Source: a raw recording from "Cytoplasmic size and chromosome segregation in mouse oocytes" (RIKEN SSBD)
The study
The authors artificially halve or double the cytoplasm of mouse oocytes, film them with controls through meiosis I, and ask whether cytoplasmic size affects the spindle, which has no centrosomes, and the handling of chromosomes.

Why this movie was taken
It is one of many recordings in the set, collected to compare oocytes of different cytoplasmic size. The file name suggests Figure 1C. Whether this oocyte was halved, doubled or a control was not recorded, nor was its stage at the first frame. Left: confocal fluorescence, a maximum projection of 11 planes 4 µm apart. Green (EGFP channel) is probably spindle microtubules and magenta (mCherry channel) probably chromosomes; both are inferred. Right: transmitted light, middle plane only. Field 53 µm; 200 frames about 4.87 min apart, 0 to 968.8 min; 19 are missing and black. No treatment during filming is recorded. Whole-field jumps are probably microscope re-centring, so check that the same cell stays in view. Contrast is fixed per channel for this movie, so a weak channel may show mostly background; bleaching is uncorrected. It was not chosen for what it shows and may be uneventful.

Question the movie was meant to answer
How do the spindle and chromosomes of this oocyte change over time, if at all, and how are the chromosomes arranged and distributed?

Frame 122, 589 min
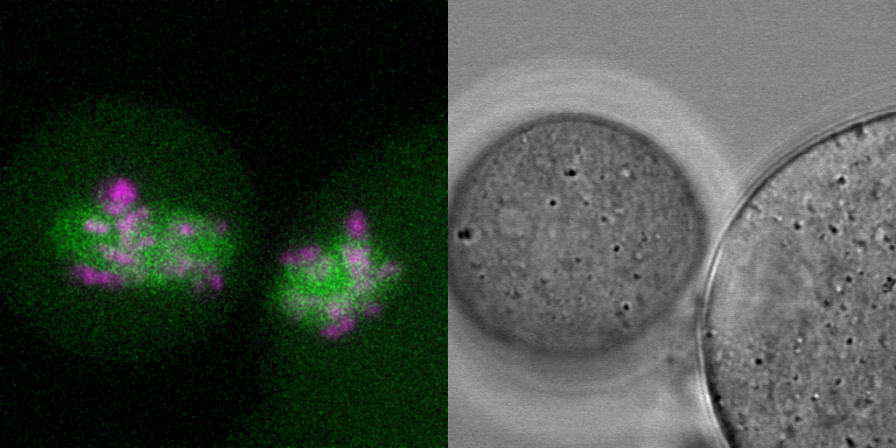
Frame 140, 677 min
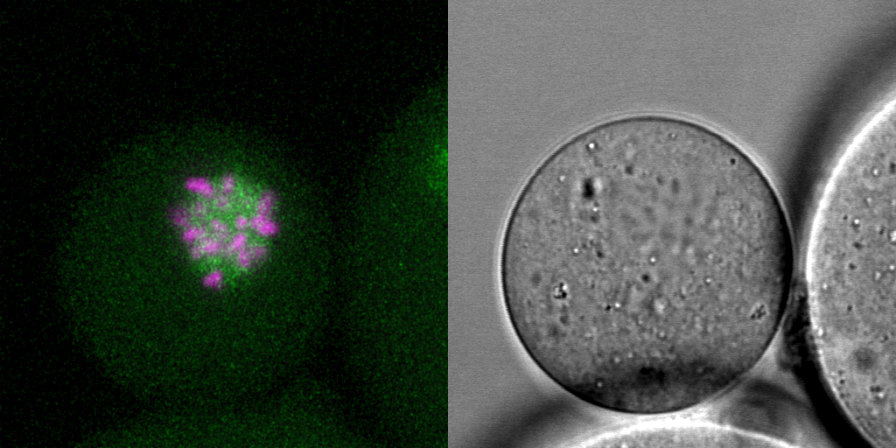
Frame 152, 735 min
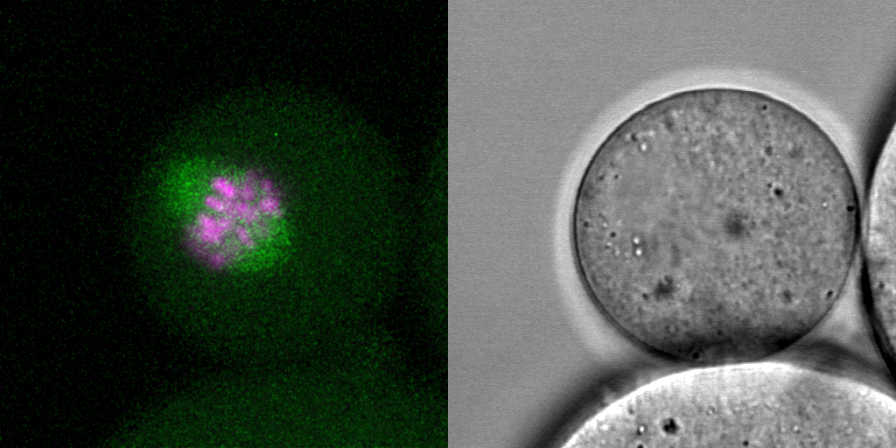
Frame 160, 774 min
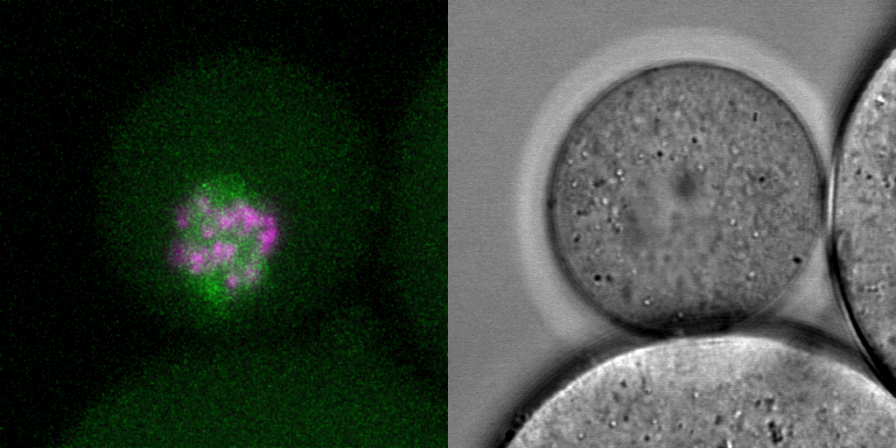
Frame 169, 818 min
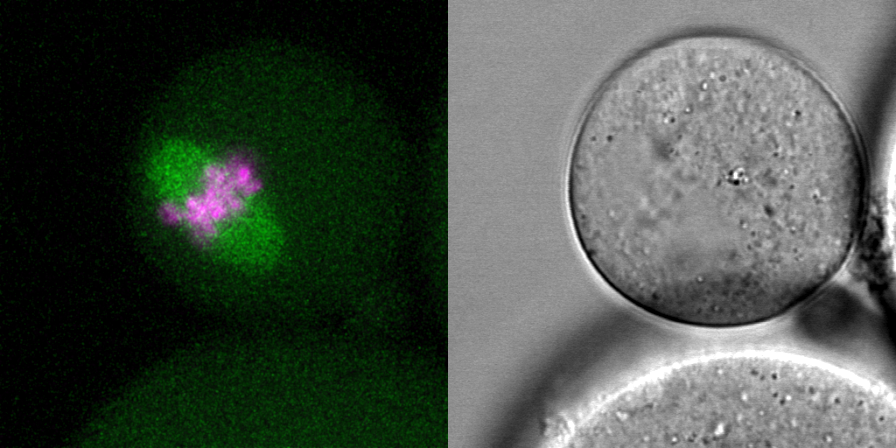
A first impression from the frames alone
An oversized first polar body builds and keeps an egg-like bipolar metaphase II spindle for more than five hours. Seen: a bipolar array with a chromosome band forms by 647 min. It reappears as a compact band (745, 818, 867 min) or a disc (677, 798, 940 min) until 969 min, with no sister separation, nucleus or furrow. Established knowledge: first polar bodies are usually much smaller and often degenerate or hold disordered chromatin. Inference: above some volume, a polar body may inherit enough tubulin, Cdk1 and Emi2/Mos activity to act as a second arrested egg. Cytoplasmic amount, not polar body identity, would then decide its fate.

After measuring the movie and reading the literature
One large polar body holds an egg-like spindle
In one mouse oocyte, probably one with halved cytoplasm, the unusually large polar body built its own two-ended spindle with lined-up chromosomes and kept it for at least four hours, probably five, without visibly dividing; why it did so was not tested.

What could not be tested comes first: no Cdk1, cyclin B or Emi2 readout, no activation, no ploidy count, and only three polar bodies. One of three shows the ordered spindle, so no rule about volume follows.

In that one the finding is real. After the first division the small daughter is joined to the oocyte by a single pinched midzone until 565 min and stays beside it until 672 min, so the cell filmed to the end is this oocyte's first polar body. It measures 33.7 um; its parent measured 60-63 um. A larger oocyte, probably whole, in another movie measures 79 um, and half that volume corresponds to 62.7 um, so this oocyte was probably halved (inference). The polar body took about 16% of the cell.

Both daughters scatter their chromosomes over a microtubule array, then gather them between two poles at about 630-650 min. The polar body is slightly later and less tidy, with a chromosome off the plate at 672 min. The plate then keeps its diameter, 12.1 +/- 0.66 um, to 969 min. Two bright poles flank it in 19 of 19 side-on frames from 706 to 910 min. Bipolarity is thus directly seen for about 4.4 h and the compact plate for 5.4 h; later views are end-on or oblique, and projection could hide separation along z. Projection is unlikely to create the paired poles. The spindle moves off-centre in projection, as an egg's does.

The other movies contrast but do not replicate. One polar body holds condensed but scattered, stretched chromosomes in a diffuse microtubule mass; another keeps a chromosome band without visible poles. The pole test finds poles in 6% and 0% of their frames, but it is weak for scattered chromosomes and lost some frames to the image edge. It also passed in only 57% of 7 frames of this oocyte's own MII spindle, at the frame edge, and 60% of 5 early polar body frames. Against a simple volume account, both smaller polar bodies also stay condensed, and blebbing, attachment, marker level and date all differ.

The best reading is a metaphase II-like state in this polar body, with arrest and cause inferred.

The idea is not new. In 2-cell-like MII oocytes made with DMSO, both halves extrude second polar bodies after sperm injection (PMC4074394), and polar body chromosomes perform meiosis II in egg cytoplasm (PMC3849472). What is left is one drug-free live record of a 16%-volume polar body keeping such a spindle. The source's abstract does not mention polar body fate; its full text was not available. The useful next step is to plot polar body volume against spindle order across the archive.

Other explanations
1. Volume is incidental; handling, attachment, chromatin damage or marker level decides. For: the other4 polar body blebs and drags stretched chromatin; those in other2 and other4 stay attached to the oocyte; their green is strong and diffuse, so excess marker might disorder them; dates and oocyte classes differ. About 40%.
2. Checkpoint or stalled metaphase rather than CSF-type arrest. For: a late outlier chromosome, ploidy unknown. Against: plate kept for nearly 5 h afterwards. About 20%, not excluded.
3. Another oocyte or fragment drifted in. Against: shared midzone and continuous view. Under 2%.
4. Projection artefact. A maximum projection can make an end-on plate look like a disc and can hide separation along z. It cannot easily produce two bright poles flanking a band in 19/19 side-on frames of a turning cell. Under 3% for bipolarity; not excluded for separation after 910 min.
5. Quiet exit late in the film. Against: no enlarged or doubled chromosome group; frame 200 is oblique with one mass. About 7%.

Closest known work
Nearest, PMC4074394 (passages opened; figures not seen): DMSO-treated mouse oocytes make large polar bodies and 2-cell-like MII oocytes; with a sperm head in each half, each extruded a second polar body and cleavage began. Same: a product of an over-equal first division behaves as an MII egg. Differs: drug-induced; the two-sided test was done in 2-cell-like oocytes; no film of persistence found in the passages read. Left as new: one drug-free live record of a polar body of about 16% volume building and keeping such a spindle.
PMC3849472 (passages opened): pig first polar body chromosomes can do meiosis II in enucleated MII oocytes; cites Wakayama & Yanagimachi 1998 for mouse offspring. Differs: nuclear transfer.
PMC7253481 (passages opened): MII cytoplasm supports bipolar spindles around MI chromosomes after fusion.
PMC12800424 and PMC4757572 (passages opened): cytoplasmic volume changed in embryos, or spindle length against volumes; no passage on first polar body spindles found.
PMC8962687, PMC11095938 (abstracts only): actin-regulator loss gives large polar bodies; later spindles not mentioned.

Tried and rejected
First circle fit (29.5 um) rejected for locking onto the spindle edge. Chromosome counts too low to use. Green-threshold sizes of the other polar bodies vary with threshold (other2 17.8-25.4, other4 22.6-29.0 um; the largest values from one frame each). The other2 parent fit (60.7 um) is not credible for a cell with two nuclei and was not used. The other2 result of 0/19 in a check counts off-frame samples as failures; a check kept 11 usable frames, with green wider along the plate (19.3 um) than across it (15.9 um). In scattered polar bodies the plate axis is poorly defined, so the pole test is weak there. The other2 polar body is followed only to frame 141. A sharp volume threshold was rejected: three polar bodies, confounded.

